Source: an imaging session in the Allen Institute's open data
# Fast motion quiets a column of visual cortex and exposes two bands of cells

Layers 2 and 3 of the mouse's primary visual cortex are usually treated as one sheet. In this mouse, slowly drifting stripes gave little reason to think otherwise: they excited sharply tuned cells throughout. Fast stripes pulled the sheet apart. They suppressed between a third and a half of all neurons, and the few that they excited lay mostly in two bands, with hardly any in the zone between.

The bands did different things. The lower one answered promptly, reported the direction of motion and grew stronger when the mouse ran. The upper one answered a third of a second later, to every direction, and grew weaker when the mouse ran. It also burst on its own in front of an empty screen.

## The circuit and the experiment

Signals from the eye pass through the thalamus to layer 4, and from there to layers 2 and 3, which send them on to other cortical areas. Layer 1, on top, holds a few inhibitory neurons among axons arriving from distant parts of the brain.

A six-month-old female mouse expressed the calcium indicator jGCaMP8s in both excitatory and inhibitory neurons, tethered to ribosomes to keep it in the cell bodies. A two-photon microscope followed 2,642 neurons for about an hour, at 10.7 frames per second. They lay in a column 400 µm wide, at eight depths from 43 to 313 µm, which runs from layer 1 to roughly the top of layer 4. Activity is given as ΔF/F, the percentage rise of a cell's fluorescence above its baseline.

The mouse had no task. It saw 1,120 trials of 2 s, separated by 1 s of grey. Gratings with a period of 25° drifted in eight directions, in alternating blocks: either at 1 cycle per second (Hz) with contrasts of 5 to 80%, or at 80% contrast and 1 to 15 Hz. Here "slow" means 1–2 Hz (25–50° per second) and "fast" means 8–15 Hz (200–375° per second). A few trials were blank, and six minutes of grey screen divided the session. The mouse mostly sat still, running at about 5 cm/s in 30 bouts of typically 8.5 s that filled 7% of the time. Visual responses come from still trials unless stated.

The standard results held. Slow, high-contrast gratings excited 43% of cells in at least one direction, and running raised those responses about 1.5-fold. The population identified the direction on virtually every held-out trial, even at only 5% contrast (chance is 12.5%).

## Fast gratings suppress much of the column, then release it

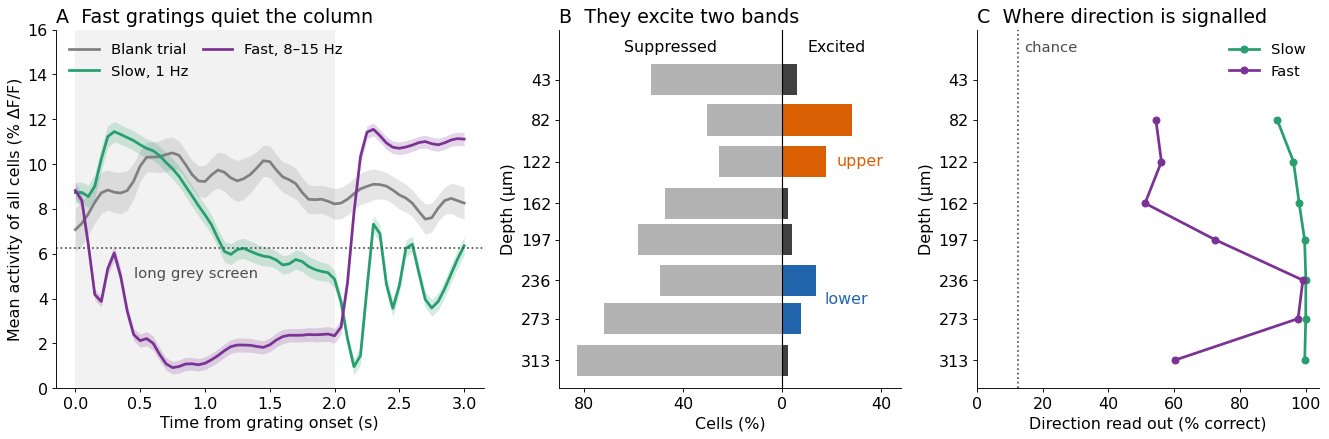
During fast gratings, mean activity fell to 1.9% ΔF/F (panel A; shading marks the stimulus). It was about 6% on the long grey screen and 9.6% on blank trials, a gap that mostly reflects a shifting baseline. Against both of those references, 54% of cells were suppressed and only 9% were excited. The surrounding tissue dimmed too, and with its light subtracted in full, 36% of cells remained suppressed. Suppression was weakest near the top of layer 2, where it affected 26% of cells at 122 µm. It was strongest at the bottom of the column, affecting 83% at 313 µm (panel B).

When a fast grating ended, the column sprang back, reaching half its rebound in 0.15 s. It then stayed high through the gap. Allowing for the shifting baseline, about 40% of cells exceeded their long-grey level, and about a quarter exceeded their blank-trial level. The grey second after a fast grating was therefore one of the busiest times for this circuit.

After a brief rise at onset, slow gratings also lowered mean activity as they grew stronger. At 1 Hz it fell from 7.3% ΔF/F at the lowest contrast to 4.6% at the highest, even as more cells became tuned to direction. A strong stimulus concentrated activity in a few cells and removed it from the rest.

Dilating blood vessels can dim a fluorescence signal, but this suppression reversed too quickly for that, and it left neighbouring cells brightly active. It was also present in the uncorrected fluorescence. Its depth profile suggests that fast motion reduces the ongoing drive rising from layer 4, either through inhibition or by quieting thalamic input. Calcium signals cannot separate those two mechanisms.

## The excited cells form two bands

Fast gratings excited 21% of cells at 82–122 µm, the upper band (115 cells). They excited only 3% at 162–197 µm. The share rose again to 11% at 236–273 µm, the lower band (90 cells), and fell to 2% at 313 µm. Each band was thus a minority, scattered among suppressed neighbours. Both peaks appeared in each half of the session. They remained when only bright cells were counted, and when a response to any one direction was enough.

The direction of fast motion was carried best at the depth of the lower band (panel C). Samples of 120 cells from 236 or 273 µm identified it on 99% and 98% of held-out trials. Equal samples from the other depths below layer 1 managed 51–72%, including the depths rich in upper-band cells. For slow gratings, all these depths scored 91% or better.

The microscope happened to record the two bands in simultaneous pairs of planes, so one could have been an optical ghost of the other. However, lower-band cells had no matching partners directly above them, and their responses were of a different kind.

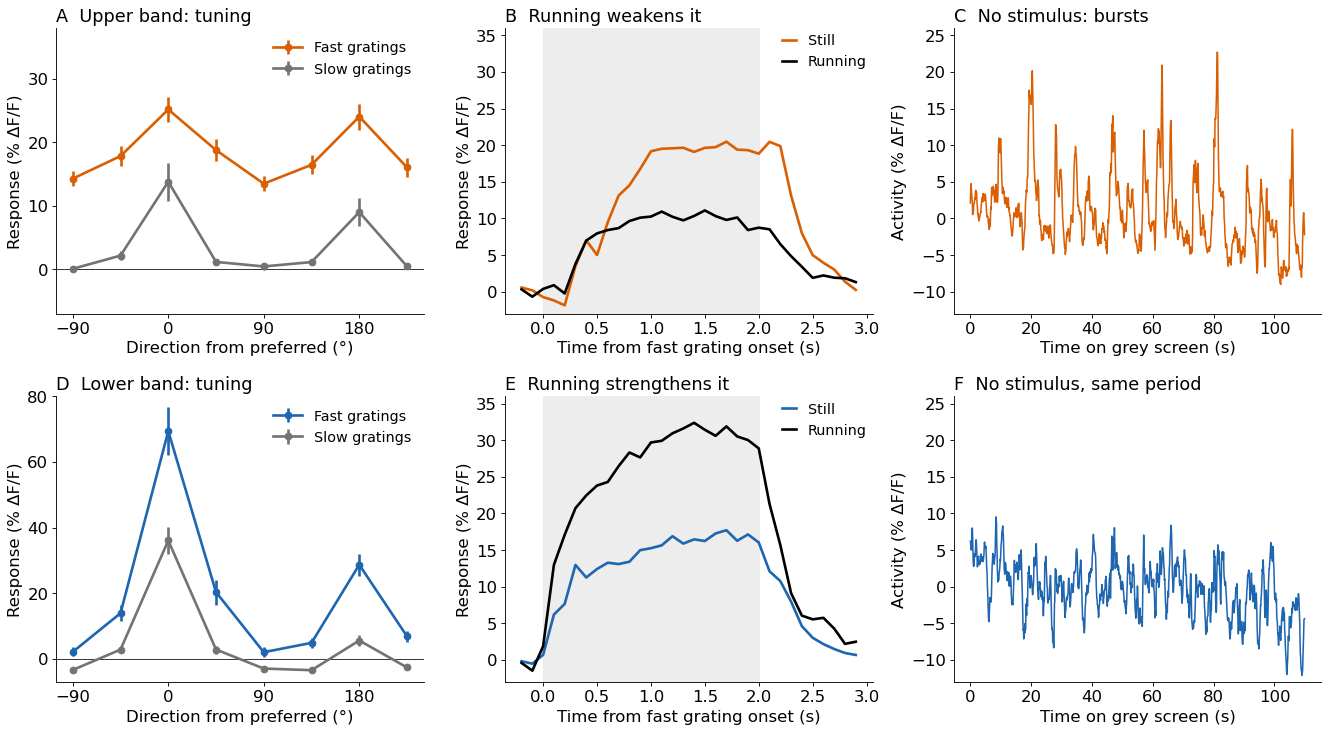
Lower-band cells behaved like classical motion detectors (panel D). With each cell's preference taken from separate trials, motion at right angles to it evoked just 3% of the best response, and opposite motion evoked 41%. The band reached half its response 0.19 s after onset.

Most upper-band cells responded to fast motion in every direction (panel A). Motion at right angles evoked 55% of the best response, and opposite motion 96%. Still, 70% of them had a preferred axis, and together they identified the axis of motion on 97% of trials, while often confusing the two directions along it. The band needed 0.55 s to reach half its response, yet it was dependable, rising above the usual blank-trial range on 97% of fast trials.

These cells were not simply sluggish or unselective. With slow gratings they were sharply tuned for orientation, and the 61 that responded clearly did so in a median of 0.17 s, against 0.54 s for fast gratings. The same neurons thus seem to have two sources of drive: an early, sharply tuned one, and a late, broadly tuned one that appears with fast motion.

The lower band's speed and selectivity fit direct input from thalamus or layer 4. The upper band's late response arrives as the rest of the column is falling quiet. My guess is that it reflects release from inhibition, amplified by excitation among the upper cells. Feedback arriving through layer 1 would fit too.

## Running pushes the bands in opposite directions

Running generally strengthens visual responses in this cortex (Niell and Stryker, 2010), and the lower band obeyed that rule. Its response to fast gratings rose to 189% of the response to identical gratings at rest (panel E). The upper band's fell to 57% (panel B). The first 0.4 s of its response was little changed, and running removed much of the later build-up.

Only 11 fast gratings coincided with running, in eight separate episodes, so the sizes are rough. Still, the upper band fell and the lower band rose on all 11. Displacement of the brain is an unlikely cause, because responses to slow gratings at the upper band's depths grew 1.3-fold during running.

Running also raised activity in the suppressed cells during fast gratings. That fits the release idea: when the column is less quiet, the upper band is less free. Among still trials, however, there was no clear seesaw. Once slow shared swings were discounted, the upper band's activity was essentially unrelated to that of the suppressed cells (correlation −0.08), so release remains a guess.

## The upper band is also a group without a stimulus

On the long grey screen, upper-band cells burst together (panel C shows an active stretch; panel F shows the lower band at the same time). There were 24 bursts in six minutes that reached at least half the size of the response to fast gratings. They lasted about 1.3 s. The lower band reached that size twice.

Other cells at the upper band's depths joined these bursts at about half the strength, and equal-sized groups of them reached the same threshold 15 to 23 times. What set the band apart was how tightly its cells moved together. Pairs of upper-band cells had a mean correlation of 0.11, against 0.05 for random pairs at the same depths. With the fluctuation common to the whole column removed, the values were 0.061 and 0.012. Lower-band pairs then stayed below 0.02, and pairs spanning the two bands below 0.01.

Shared direction preference bound cells far more weakly. Pairs preferring the same direction correlated only 0.007 more than pairs preferring perpendicular directions, a small difference, though larger than in any shuffle.

Fast motion therefore seems to recruit a group that already exists, held together by mutual connections or a common input. The bursts were not full replays of the visual response, because the rest of the column rose slightly during them instead of falling.

## The resting column rings when a slow grating ends

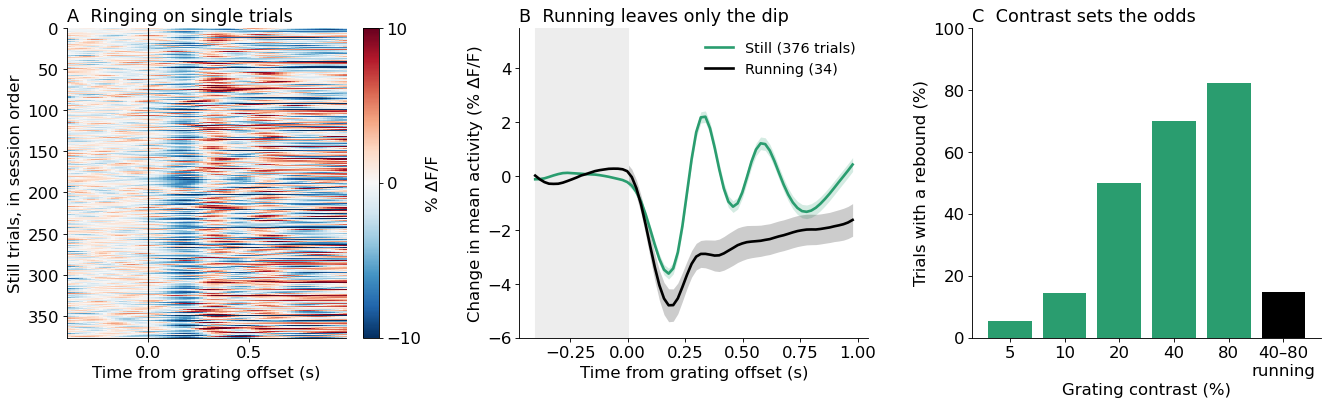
The end of a slow grating had a very different effect from the end of a fast one. Activity dropped to a trough at 0.19 s, then peaked at 0.32 s and again at 0.58 s, a damped rhythm of about 4 Hz. It was visible on single trials throughout the session (panel A). The first rebound was detectable in 68% of cells, or about 45% with the light of the surrounding tissue subtracted in full. Its timing differed by no more than about 30 ms across depths.

At rest, a rebound followed 77% of slow gratings of 40–80% contrast, by a criterion that blank and faintest trials met 5% of the time. Its probability climbed with contrast, reaching one half at 20% (panel C). During running the initial dip remained, but the rebound occurred on only 5 of 34 trials (panel B). It was back on 9 of 12 trials within 3 s of stopping. Whatever blocks the rhythm follows movement closely.

The ringing was not an echo in the cells that had just been driven. A cell's first rebound measured 4.7% ΔF/F after its preferred grating and 4.5% after the perpendicular one, although its responses to those gratings were very different. Sharp population peaks also arose on the grey screen about 11 times a minute, and favoured similar cells (correlation across cells 0.49).

A similar dip and rebound followed the onset of 71% of 15 Hz gratings. Gratings of 4 and 8 Hz began with nearly as deep a dip, yet a rebound followed on only 8% and 23% of trials. A sudden fall in cortical activity precedes the ringing, but is not enough to start it.

Electrical recordings have described a 3–6 Hz rhythm in mouse visual cortex that follows stimulus offset (Einstein and colleagues, 2017) and vanishes with movement (Senzai and colleagues, 2019). It has been tied to the loop between thalamus and cortex (Nestvogel and McCormick, 2022), and this is very probably the same rhythm. Rebound bursts in thalamic cells are a plausible source, but the thalamus was not recorded.

## Layer 1 marks the start of a run

Across 25 runs that began from rest, 21 of the 34 layer 1 cells (62%) were strongly activated, rising by more than half their usual fluctuation. Below 100 µm, only 14% of cells were. The upper band leaned the other way: about 40% of its cells fell, mostly slightly, and 6% rose.

Layer 1 activity began to rise in the last half second before the wheel first moved. Neither these cells nor the running-activated cells as a whole gave any warning one or two seconds ahead. Such a short lead could reflect a change of posture before the first step, so it does not show that the cortex anticipates the decision to run.

Because layer 1 neurons are inhibitory and sit among the dendrites of the cells below, they are candidates for restraining the upper band during movement. Their opposite behaviour fits that guess but does not establish a connection.

## A long afterglow of running is probably mostly blood

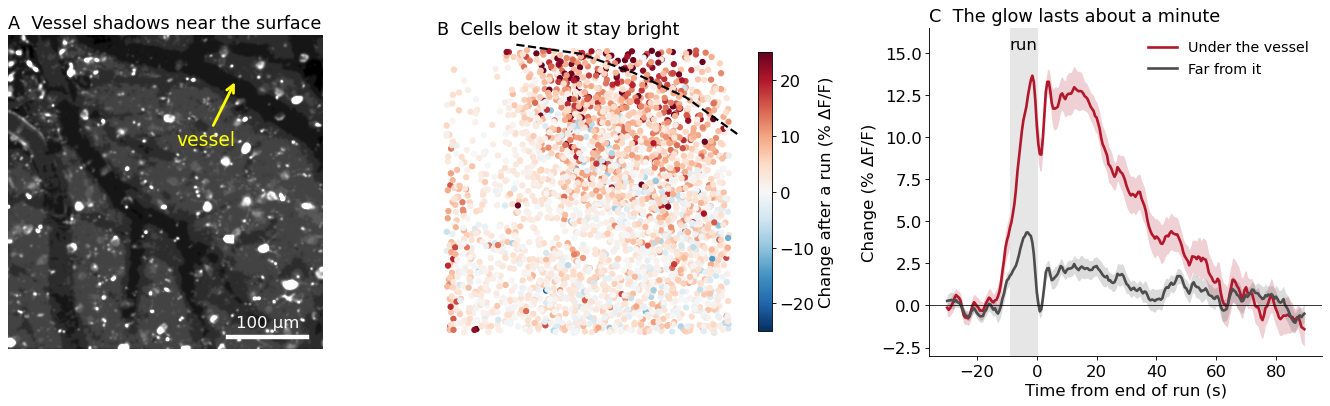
After a run, 61% of cells stayed brighter than before, which looks at first like a lasting state of arousal. But the effect had a location. It was concentrated beneath one large surface vessel, and cut across the imaged depths (panels A and B).

Between 4 and 22 s after a run, cells within 50 µm of the vessel's course were brighter by 12% ΔF/F, while distant cells gained 2%. The glow under the vessel followed all 20 well-isolated runs, halved in about 30 s and was gone in about a minute (panel C). It involved 99% of the cells there, and it lifted their quietest moments almost as much as their average. The surrounding tissue brightened too.

Vessels of the dura, the membrane covering the brain, constrict during locomotion (Gao and Drew, 2016), and changes in blood volume alter two-photon signals even from indicators that do not sense activity (Yogesh and colleagues, 2025). A narrowing vessel letting more light through is the simplest explanation, although its diameter was not measured. Large calcium transients beneath it were also detected 1.6 times as often after a run, which better illumination or real firing could produce, so a neural share remains possible. The two bands, and their opposite responses to running, persisted among cells far from this vessel, although there the upper band fell less, to 79% of its resting response.

## What remains open

This is one column in one mouse, with no labels for cell type and no record here of pupil size or eye movements, so running cannot be separated from arousal. Fast gratings also make each point on the screen flicker, and no stimulus tested flicker alone. The two bands may be distinct types of neuron, or a local feature of this patch of cortex. Either way, averaging across layers 2 and 3 would have reported that fast motion merely suppresses them. It would have missed one thin band that signals which way things move, and another that signals, late and more strongly at rest, that something is moving or flickering fast.

